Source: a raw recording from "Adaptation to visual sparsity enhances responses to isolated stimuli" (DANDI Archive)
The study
The authors use two-photon microscopy to image genetically targeted neurons of the motion-vision pathways in the optic lobe of living, head-fixed flies viewing light and dark patterns. They ask whether and how these neurons adapt to stimulus sparsity, that is, whether contrast changes are rare and isolated or dense.

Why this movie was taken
It is one recording of many, covering several cell types and flies, and was not chosen for what it shows. It images L5 lamina neurons (ON pathway) expressing GCaMP6f (brighter = more calcium; split-GAL4 R21A05AD; R31H09DBD) in a female 2-7 days old. One optical plane. Top: fluorescence, background-subtracted. Bottom: change from each pixel's median in the clip (grey none, white brighter, black dimmer). This is the first minute (0-59.69 s) of a 15 min recording: 195 frames, 4 raw frames averaged in each, about 0.31 s apart at the stated 13 frames/s (the file also carries a conflicting rate of 3). Stimulus identity and times are not recorded, nor is the scale. Images are smoothed, contrast is fixed, and bleaching is not corrected. Speckle is photon noise; paired black and white edges may be tissue motion, and faint stripes stray stimulus light. The view may be rotated or mirrored.

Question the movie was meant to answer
Does calcium in L5 neurons change while the fly is in the visual experiment, and if so when, where and in which direction?

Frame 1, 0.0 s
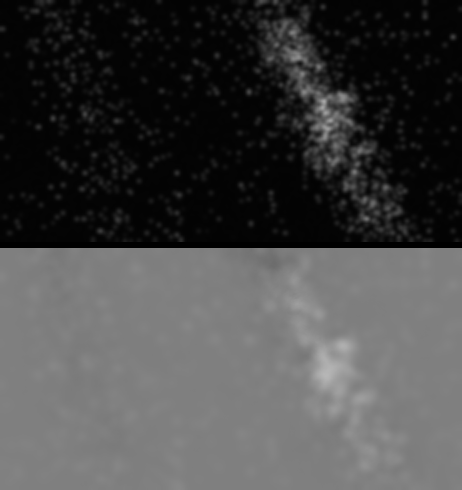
The film shows the terminals of L5 neurons, one per column of the fly's eye map, so neighbouring terminals report neighbouring points in visual space. L5 cells have their somata at the lamina, have little dendrite there, and branch mainly in the medulla, in layers M1-M2 and M5. The bright diagonal band is probably the terminals of many columns in one of these layers, and the faint, scattered signal running beside it may be the other layer, weakly labelled or partly out of plane.

From other work, photoreceptors inhibit L1, L1 releases inhibitory glutamate, and L5 is a main L1 target, so brightening should relieve inhibition and raise L5 calcium. L5 then feeds ON-pathway neurons such as Mi1 and Mi4. The experiment asks whether such responses depend on how sparse the contrast changes are.

Here GCaMP6f signal along most of the band lies above its clip median, most strongly in a patch midway along it, while the band's upper end sits slightly below. Those columns may be holding more calcium than usual, perhaps because they were recently excited. With one frame and no stimulus record, bleaching over the minute or a small tissue shift could also contribute; a later fall and recovery in place would favour calcium.

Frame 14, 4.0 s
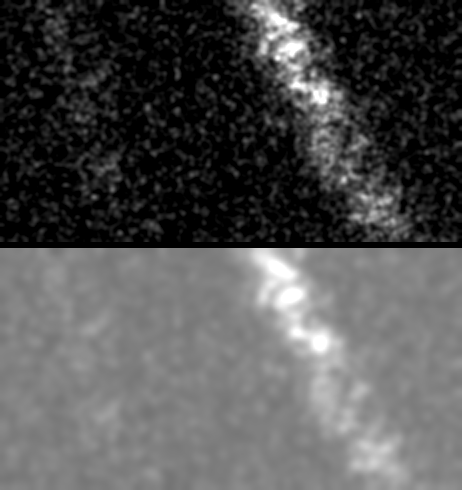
L5 terminals have just taken up calcium along the whole band. GCaMP6f signal first fell back from its starting level to about its median within 1-2 s and stayed low, with parts of the band slightly below it. It then jumped between 3.4 and 4.0 s, most strongly in discrete clumps toward the upper end, which are probably the terminals of single columns or small groups of them. The fainter layer alongside brightened slightly too.

Speckle also rose across the whole field, starting just before the jump, which suggests the display had turned bright and leaked into the detector. Leaked light alone would not favour the terminals this strongly, so most of the rise is probably an ON response: less glutamate from L1 relieves inhibition, letting L5 depolarise. The uneven strength could reflect pattern position, reporter expression or focus.

The early decline was too fast for bleaching, so the opening elevation was more likely calcium left from earlier activity, although tissue movement could contribute.

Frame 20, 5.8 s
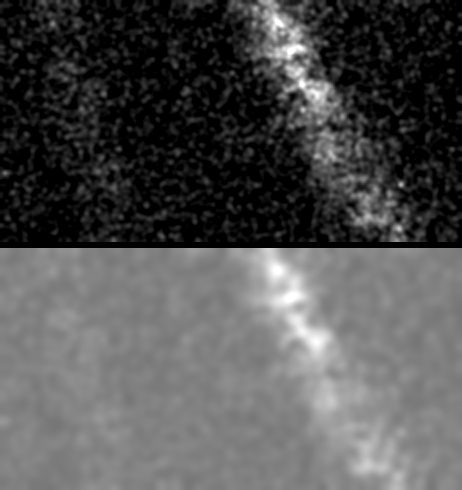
L5 terminals have gone through a full calcium cycle and are being driven again. GCaMP6f signal along the band fell from its peak at 4.0 s to about its median by 4.9-5.2 s, then jumped back within one frame at 5.8 s. The same upper columns again respond most strongly, so the unevenness is a stable property, such as expression, focus or the part of visual space they see.

Timing strengthens the calcium reading. Background speckle, the probable sign of a bright display, had dropped by 4.6 s while the terminals were still elevated, and it returned at 5.5 s before they brightened. Leaked light would show no such lag.

The fall had begun by 4.3 s, with speckle still high, so the response may be partly transient. Darkening probably completes it, as L1 depolarises and its glutamate inhibits L5 again, with calcium clearance and GCaMP6f kinetics slowing the visible decay. The slightly lower second peak is too little evidence for adaptation.

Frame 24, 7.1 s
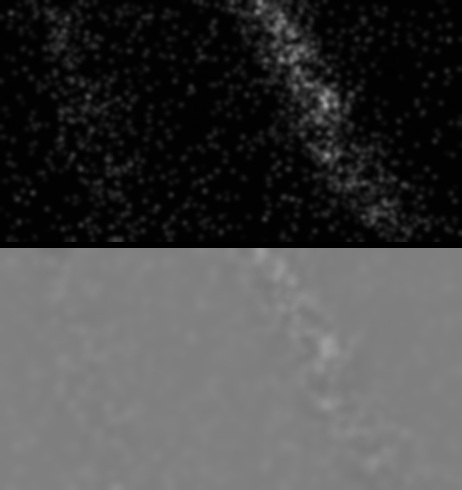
L5 terminals have completed a second calcium cycle much like the first. GCaMP6f signal stayed high through 6.2 s, fell clearly by 6.5 s and was close to its median along most of the band by 7.1 s. The repeat, with onsets about 2 s apart, makes stimulus drive more likely than spontaneous activity or movement.

This cycle is weaker evidence for a transient ON response than the first. Only the lower columns had begun to slip by 6.2 s in full light; the upper ones fell in the averaged 6.5 s frame, during which background speckle, the probable sign of a bright display, was already dropping. By 6.8 s most of the speckle had gone while the terminals, and faintly the layer alongside, remained slightly elevated, which fits lingering calcium and slow GCaMP6f unbinding after L1 inhibition returns.

A mid-band patch is the last to settle, so those columns may clear calcium more slowly or see darkening later. The band shows no consistent dip below median, but low resting fluorescence could hide inhibition.

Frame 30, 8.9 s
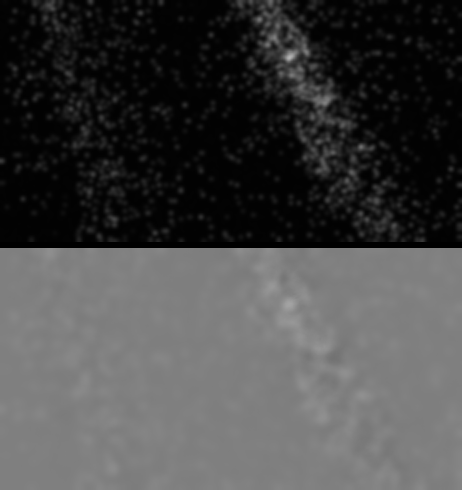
L5 terminals have run through a third calcium cycle, and this one began from a lower trough. At 7.4 s GCaMP6f signal dipped slightly below median along the upper and middle band, so my last note spoke too soon about there being no consistent dip. Darkness-driven glutamate release from L1 probably holds calcium down there, but the median includes response periods, so this need not be below rest.

Background speckle returned by 7.7 s with a modest rise in the band, partly leaked light; the terminals then peaked at 8.0 s. Speckle onsets roughly 2 s apart suggest a repeating, broad bright phase that reaches all these columns nearly together. The upper columns and the mid-band patch again respond most, and the layer alongside brightens weakly.

Calcium falls by 8.3 s while speckle stays high, strengthening the case for a transient ON response. By 8.9 s only a small elevation remains, now mainly in the upper columns, so the mid-band patch is not consistently slowest. The peaks show no progressive decline.

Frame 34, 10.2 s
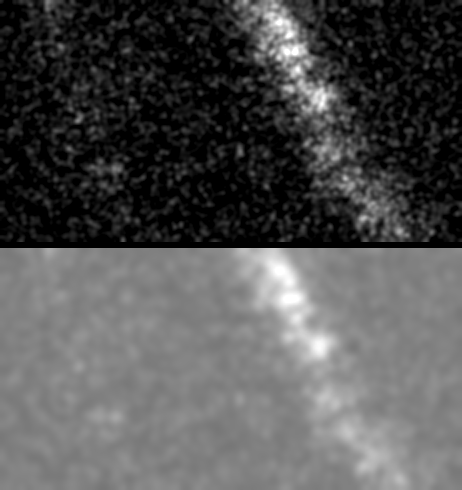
L5 terminals have entered a fourth calcium cycle, again from a trough. GCaMP6f signal in the lower half of the band slipped below median at 9.2 s, while background speckle was still low; the upper columns were then only back at median and dipped below it at 9.5 s. This repeats the 7.4 s dip and fits L1 glutamate holding calcium down in the dark phase, although the dip is shallow and the band was also moving slightly.

Speckle began to return within the 9.5 s frame, with the terminals still low. They jumped at 9.8 s and rose further by 10.2 s. The lag is one averaged frame at most, compatible with relief from L1 inhibition plus GCaMP6f rise time. The upper columns again lead in strength, but the whole band responds, down to its lower end, and the layer alongside brightens only in weak patches.

Calcium has not started to fall while speckle stays high, so any transience takes longer than these two frames to show. This strong rise gives no hint of adaptation so far.

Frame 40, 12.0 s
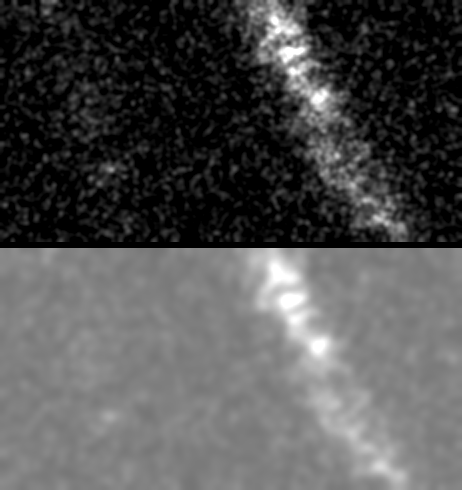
L5 terminals have finished their fourth calcium cycle and started a fifth, with no sign of weakening. GCaMP6f signal fell by 10.5 s while background speckle was still high, so the transience I could not see last time is present here too. After speckle dropped at 10.8 s, elevated calcium persisted mainly in the upper columns. The band neared its median by 11.1 s and dipped slightly below it, mostly mid-band, at 11.4 s. The decay therefore probably has two parts: a response that relaxes during light, then renewed L1 glutamate inhibition in darkness, slowed by calcium clearance and the indicator.

Speckle returned at 11.7 s with the terminals only around median, and they jumped along the whole band at 12.0 s. This again argues against leaked light alone, although averaging limits how precisely the lag can be read. The upper columns are at least as bright as at 10.2 s. Five similar rises about 2 s apart suggest a regularly alternating bright and dark display that L5 follows without obvious adaptation so far.

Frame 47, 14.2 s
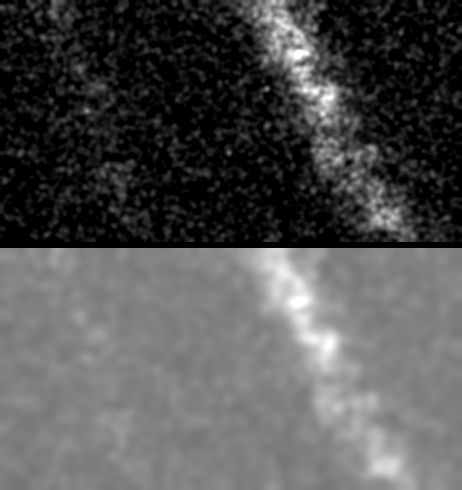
L5 terminals have completed their fifth calcium cycle and begun a sixth. GCaMP6f signal peaked at 12.0 s and had already eased by 12.3 s with background speckle at full strength, so the response is again transient within the light phase; the steeper fall at 12.6 s overlaps the display turning dark. L1's light response probably relaxes in light, restoring some glutamate inhibition. Only a weak elevation, mostly in the upper columns, outlasted the speckle at 12.9 s. By 13.5 s the upper and middle band had again dipped below median, consistent with inhibition in darkness.

At 13.5 s speckle filled only the last-scanned edge, suggesting that the display brightened just as that averaged frame was ending. The terminals rose moderately at 13.8 s, perhaps partly from leaked light, then strongly at 14.2 s without an obvious speckle increase. The second step is therefore mostly calcium building up, slowed by indicator kinetics.

Upper, middle and lower columns all reach nearly the same levels as at 12.0 s. The band has shifted slightly sideways, but once that is allowed for, the balance along it is unchanged, with no sign of adaptation.

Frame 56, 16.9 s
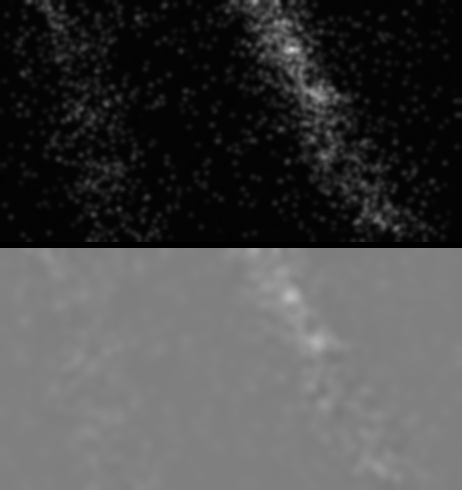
L5 terminals have completed a sixth calcium cycle and most of a seventh, at the same pace and with no clear weakening. GCaMP6f signal was already falling at 14.5 s with background speckle still high. At 14.8 s speckle was fading and nearly absent at the last-scanned edge, so the display darkened within that averaged frame. The signal stayed modestly elevated, mainly in the upper columns, then sank below median by 15.4 s, again consistent with renewed L1 glutamate inhibition plus slow calcium clearance.

By 16.0 s the whole band was bright again, about 2 s after the last rise, and the upper columns crept slightly higher at 16.3 s. All parts matched their previous peak, so seven responses have shown no steady decline. By 16.6 s calcium had fallen with speckle still high, by about a third in the upper columns and about half in the lower ones, whose response is probably more transient.

At 16.9 s, with speckle low, the neighbouring layer remains faintly above median. Leaked light cannot easily explain this, which favours lingering calcium there too.

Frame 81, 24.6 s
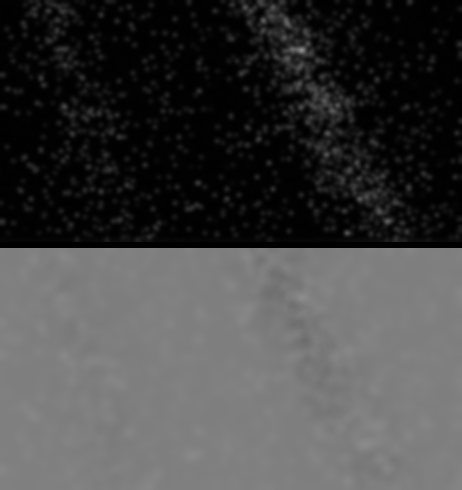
L5 terminals have left the 2 s rhythm and settled at a lower calcium level than in any earlier trough. GCaMP6f signal fell below median at 17.5 s and declined slowly to a plateau of about 40% of median in the upper and middle band around 20-23 s; the neighbouring layer dimmed too. The old rhythm predicts peaks near 18, 20 and 22 s, but none occurred.

The display probably stayed dark, since background speckle remained at its sparse level throughout. Without repeated ON drive, L1 glutamate would keep L5 inhibited while calcium clears. The earlier troughs were therefore probably incomplete decays, not the resting floor. Adaptation is not needed to explain the low level.

From about 23.5 s calcium creeps up along the whole band and in the neighbouring layer, reaching roughly 80% of median by 24.6 s while speckle has scarcely changed. This is probably the foot of a new ON drive too dim or too local to leak much light into the detector. Such a recovery argues against bleaching.

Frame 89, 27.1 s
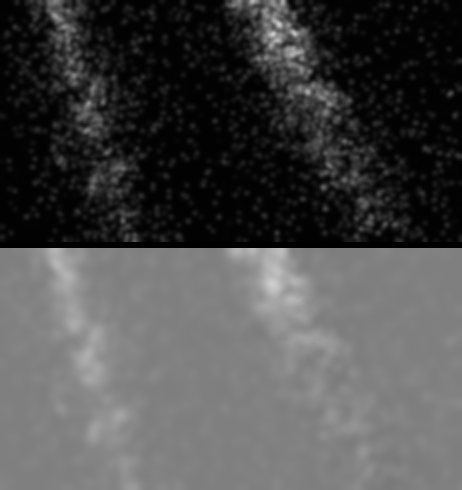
L5 terminals have recovered from the long low period, and both arbor layers now stand well above their medians. GCaMP6f signal in the upper and middle columns of the main band rose through 24.9 s to a modest peak at 25.5-25.8 s, then eased toward median by 26.8 s. This is probably renewed ON drive relieving L1's glutamate inhibition. Background speckle rose only faintly, far below its level in the 2 s rhythm, so probably only part of the display is bright.

The neighbouring layer ran ahead of the main band. It brightened in a lower patch at 26.2 s and along its upper part at 26.8 s, then reached about five times its median at 27.1 s, when the main band was only starting to surge at its upper end. The band barely moved meanwhile, and a recording of L5 in another fly shows the same lead at this time, so a focus change is an unlikely cause. During the 2 s rhythm both layers rose together, so the second arbor is not intrinsically faster. More probably the plane cuts the two layers in different columns, and a bright feature reached those of the second layer first.

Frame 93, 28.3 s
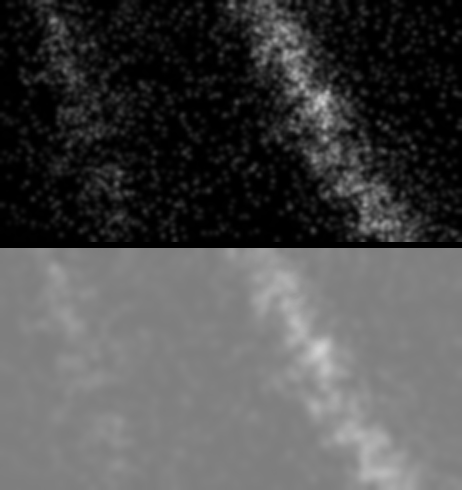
L5 terminals have fired a strong, brief calcium response, far above the modest peak at 25.5-25.8 s. GCaMP6f signal surged in the upper columns at 27.4 s while the lower end lagged. By 27.7 s the middle and lower columns peaked, then the band faded through 28.0 s to two to three times its median at 28.3 s. The same mid-band clump dimmed largely in place, so the decay is mostly calcium clearance as drive wanes, probably with L1's glutamate inhibition returning.

The delay grows smoothly along the band, to about 0.35 s at the lower end, unlike the nearly simultaneous responses of the 2 s rhythm. A bright pattern reaching neighbouring columns in turn is the likely cause; the band hardly moved. Background speckle is weak but persists throughout, so no darkening is evident.

The neighbouring layer had peaked one frame earlier and dropped to about two thirds of that peak, then stayed well above median while the main band surged and fell. Its earlier peak fits columns the pattern reached sooner, better than tissue moving in and out of focus.

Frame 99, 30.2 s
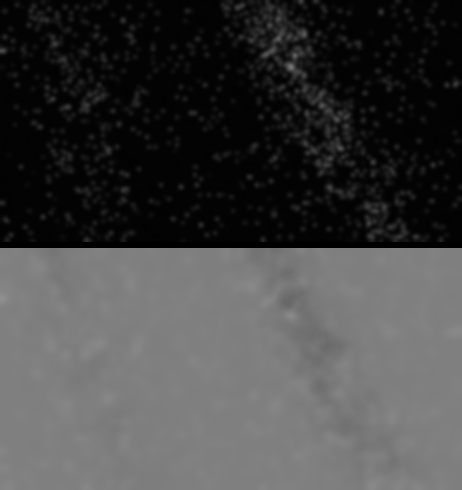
L5 terminals have cleared the calcium from their strong response and dropped back into an inhibited-looking state. GCaMP6f signal, still two to three times its median at 28.3 s, fell along the whole band through 28.6 s, while background speckle was near its highest for this episode, and was close to median by 28.9 s as speckle thinned. The early part of the fall again fits a response that relaxes during light. The upper and middle columns then sank below median between 29.5 and 30.2 s. Darkening probably lets L1 release more glutamate, holding L5 down as remaining calcium is pumped out.

A mid-band clump stood out at 29.2 s but was gone by 29.5 s; paired edges nearby make tissue movement a likelier cause than a separate response.

The neighbouring layer faded over the same second, its lower patch last. This shared decline suggests that calcium falls in both arbor layers, even though their rises were offset in time.

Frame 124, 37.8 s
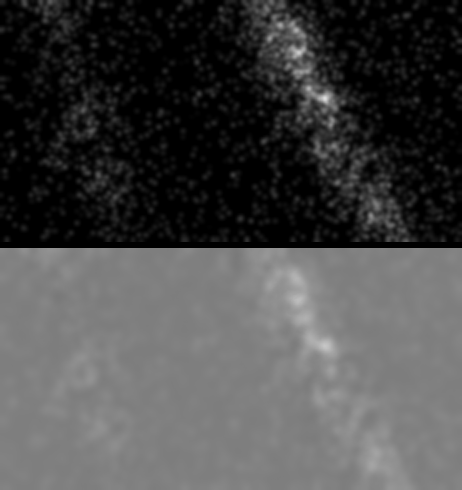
L5 terminals sat in a quiet, probably inhibited state for about six seconds, then took up calcium gradually along the whole band. GCaMP6f signal was lowest near 30.8 s, at about half of median, and then hovered a little below median through 36.0 s with sparse background speckle and no clear response. That is about twice the level at 20-23 s in the upper and middle columns, so calcium has not reached that floor. Weak residual drive or a small tissue shift, seen around 33 s, could hold the signal up; L1 probably keeps releasing some glutamate in a dark or static display.

From about 36.6 s the band climbed steadily for over a second, with speckle rising only slightly. By 37.8 s all columns were at about twice median, most strongly a mid-band clump. This slow build-up fits a bright feature gradually entering the display and relieving that inhibition, rather than a single broad ON step. Leaked light cannot explain the clumps.

The neighbouring layer also brightened in clumps over the same second, so both arbor layers gain calcium. The recovery after a long low period argues against bleaching or lasting loss of responsiveness.

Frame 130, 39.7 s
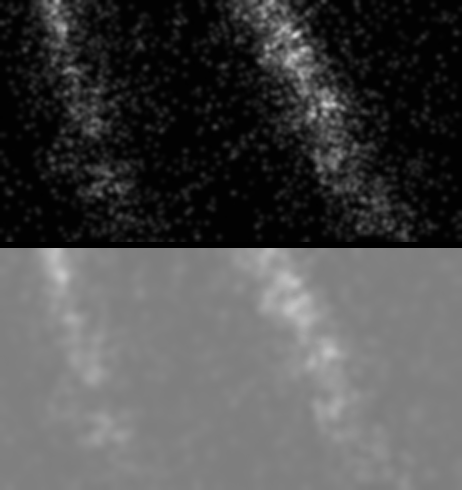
L5 terminals have fired one of their strongest responses yet, and 37.8 s was only its foot. GCaMP6f signal climbed by 38.2 s, surged at 38.5-38.8 s, then fell through 39.7 s to a level still two to three times median in the upper and middle columns. The bright mid-band clump rose and dimmed largely in place, which supports real calcium entry and clearance. Background speckle held its modest level through the fall, so the response probably relaxes during light as some L1 glutamate inhibition returns.

The lower columns led by about 0.4 s, bright by 38.5 s and already fading at 38.8 s as the upper ones peaked. Near 27.4 s they lagged, so this is no fixed delay; a pattern crossing the columns the other way is the likely cause, since the band hardly moved.

The neighbouring layer stayed weak during the surge, then peaked at 39.1 s in its lower part and 39.4 s in its upper part while the main band fell. It led near 27 s, and an L5 recording from another fly shows the same reversal, so neither refocusing nor a slower arbor explains it well. Its columns probably see a different place, reached later this time.

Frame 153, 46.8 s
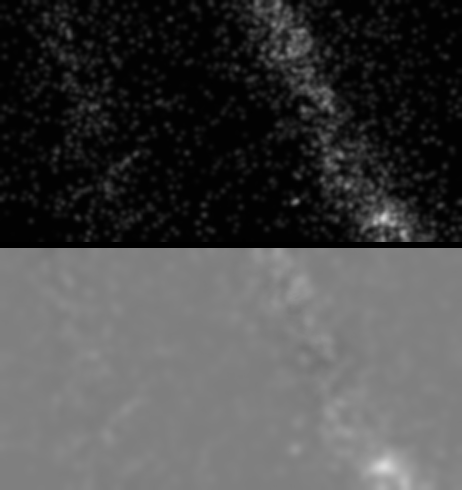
L5 terminals have cleared their calcium, passed through a third quiet period and begun to recover. GCaMP6f signal in both layers lingered on a shoulder to about 40.3 s, then fell, and the main band was below median from about 41.5 to 45.2 s, reaching the same low floor as at 20-23 s. Some background speckle remained at 41.5 s, so calcium probably dropped before full darkness, with sustained L1 glutamate then holding it down. Low periods starting near 18, 30 and 42 s hint at a stimulus alternating between driven and quiet blocks; the repeated recovery and unchanged floor argue against bleaching and progressive loss of responsiveness.

The upper and middle columns then rose to a small peak at 45.8 s and eased by 46.5 s, much like the modest rise at 25.5-25.8 s. At 46.8 s one lower clump jumped far above its neighbours while the rest of the band stayed near or slightly above median. Those columns led near 38.5 s, so they probably see a bright feature first. The band has hardly moved, although a thin process, probably a neurite, appears faintly beside the neighbouring layer, so a small plane change is possible.

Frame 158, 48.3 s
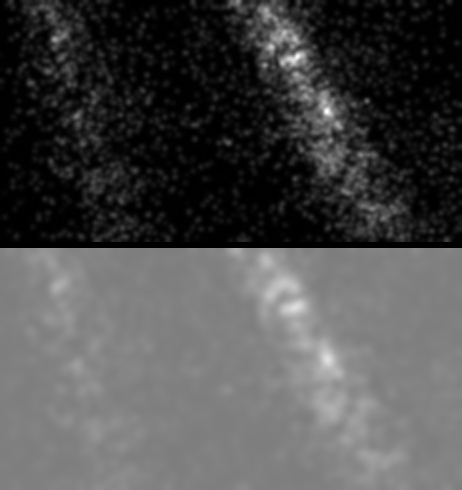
L5 terminals have fired another very strong response, which swept along the column map from the lower columns to the upper ones in about 0.4 s. The clump at 46.8 s was its leading edge. GCaMP6f signal filled the lower and middle columns by 47.1 s. At 47.4 s it peaked in the middle and upper ones while the lower were already dimming, then fell everywhere, to about two and a half times median by 48.3 s. A bright pattern crossing visual space would relieve L1's glutamate inhibition in neighbouring columns in turn.

The neighbouring layer followed the same order, with middle and lower patches at 47.1 s and the upper part at 47.4 s, then faded alongside the main band. Both arbors therefore gain calcium nearly together when the pattern travels along the band, unlike the offsets near 27 and 39 s. That fits their difference in timing being set by the direction of the pattern.

Background speckle stayed raised, and was strongest at 47.7 s, so calcium is again falling without obvious darkening.

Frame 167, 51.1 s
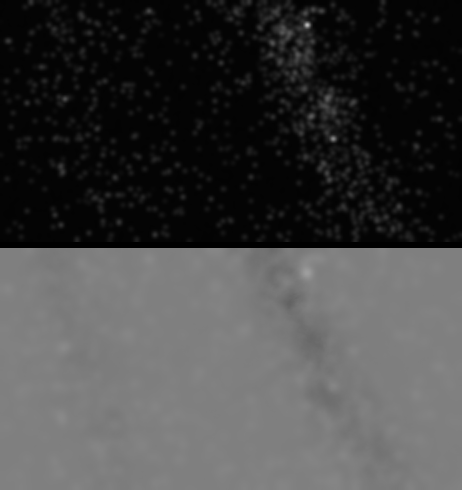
L5 terminals have cleared the calcium from their very strong response and entered a fourth low period. GCaMP6f signal fell quickly, from about two and a half times median at 48.3 s to close to median in the main band by 49.2 s, while background speckle was still raised. It sank more slowly as speckle thinned, and most of the band was below median by 50.5-51.1 s. This again fits two steps: a response that relaxes in light, then L1 glutamate holding L5 down in probable darkness while calcium is cleared.

The neighbouring layer was still about twice its median at 49.2 s and was below median by 51.1 s. Its arbors may clear calcium more slowly, or their columns may have been driven slightly later; some tissue movement at that moment adds uncertainty.

This low period began near 50 s, earlier than the roughly 12 s spacing of the last three predicts, which weakens my idea of regular driven and quiet blocks.

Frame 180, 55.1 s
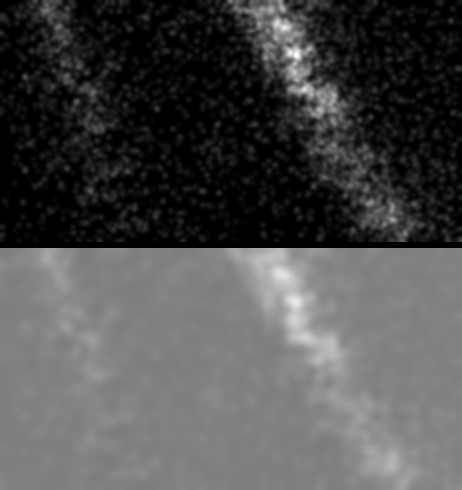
L5 terminals have left their shortest low period since the 2 s rhythm stopped and are now building calcium in steps. GCaMP6f signal stayed below median along most of the main band through 52.3 s with sparse background speckle, then reached about median at 52.9 s as speckle thickened, again fitting light relieving L1's glutamate inhibition. It climbed through 53.8 s to a first plateau of more than twice median across all columns at 54.5-54.8 s.

That climb is slower than GCaMP6f alone should impose, so drive probably grew or arrived in steps, as in the small rises at 25.5-25.8 and 45.8 s that came ahead of the strong responses. The upper and middle columns led, and the lower end caught up by 54.5 s, roughly the reverse of the sweep near 47 s. This weakens any fixed delay and fits a changing pattern.

At 55.1 s the upper columns have started a second, steeper rise, to over three times median, while the lower half has eased slightly. The neighbouring layer rises too, clearest in its upper part, supporting shared calcium entry. The band moved very little over this second, so focus is an unlikely cause.

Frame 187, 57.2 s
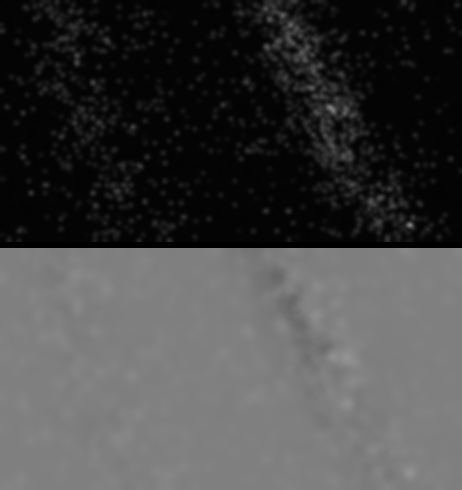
L5 terminals have fired a very strong response, the surge that began at the band's upper end at 55.1 s. GCaMP6f signal peaked in the upper and middle columns at 55.4 s. At 55.7 s those columns were already dimming as the lower end peaked, about 0.35 s behind. This sweep runs opposite to the one near 47 s and the same way as the one near 27 s, which fits bright features crossing visual space in different directions. The band hardly moved through the surge, so displacement does not explain the lag.

The neighbouring layer peaked at 55.4 s along its length and then faded, supporting shared calcium entry in both arbors.

The upper columns had fallen by about a third at 55.7 s with background speckle near its highest for this episode, again suggesting a response that relaxes during light. As speckle thinned from 56.0 s, the terminals neared median at 56.6 s, and the band had dipped below it by 57.2 s, probably as L1 glutamate inhibition returned. A sideways shift of the band around 57 s brightens its opposite flank, but the dip remains once the shift is allowed for.

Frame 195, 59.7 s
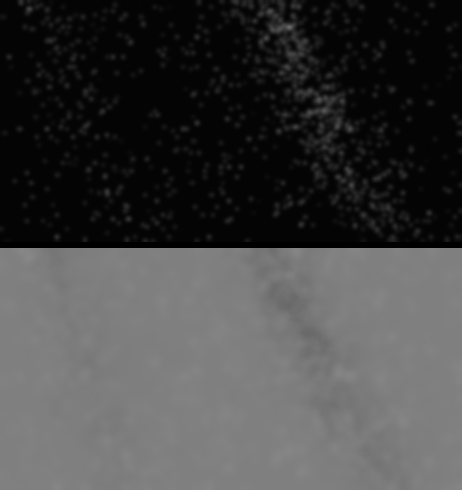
L5 terminals have settled into a fifth low period, with calcium down along the whole column map. The bright flank seen at 57.2 s was gone by 57.5 s, leaving GCaMP6f signal at about half of median in the upper, middle and lower columns alike; the lower dip looks weaker only because those columns are dimmer. The dip is therefore mostly a real calcium fall rather than tissue movement. The neighbouring layer is low too, supporting a shared decline in both arbors.

The level then barely changed through 59.7 s, with background speckle sparse, and it matches the floors at 20-23 and 43-44 s. L5 has probably reached the level set by sustained L1 glutamate in a dark or static display. Bleaching would not produce so quick a drop followed by a plateau, nor leave the floor unchanged over 40 s.

Over the minute, L5 calcium rose and fell repeatedly, probably with light, and the late responses were as strong as any. No progressive weakening is visible, but without the stimulus record, adaptation to sparsity cannot be tested here.

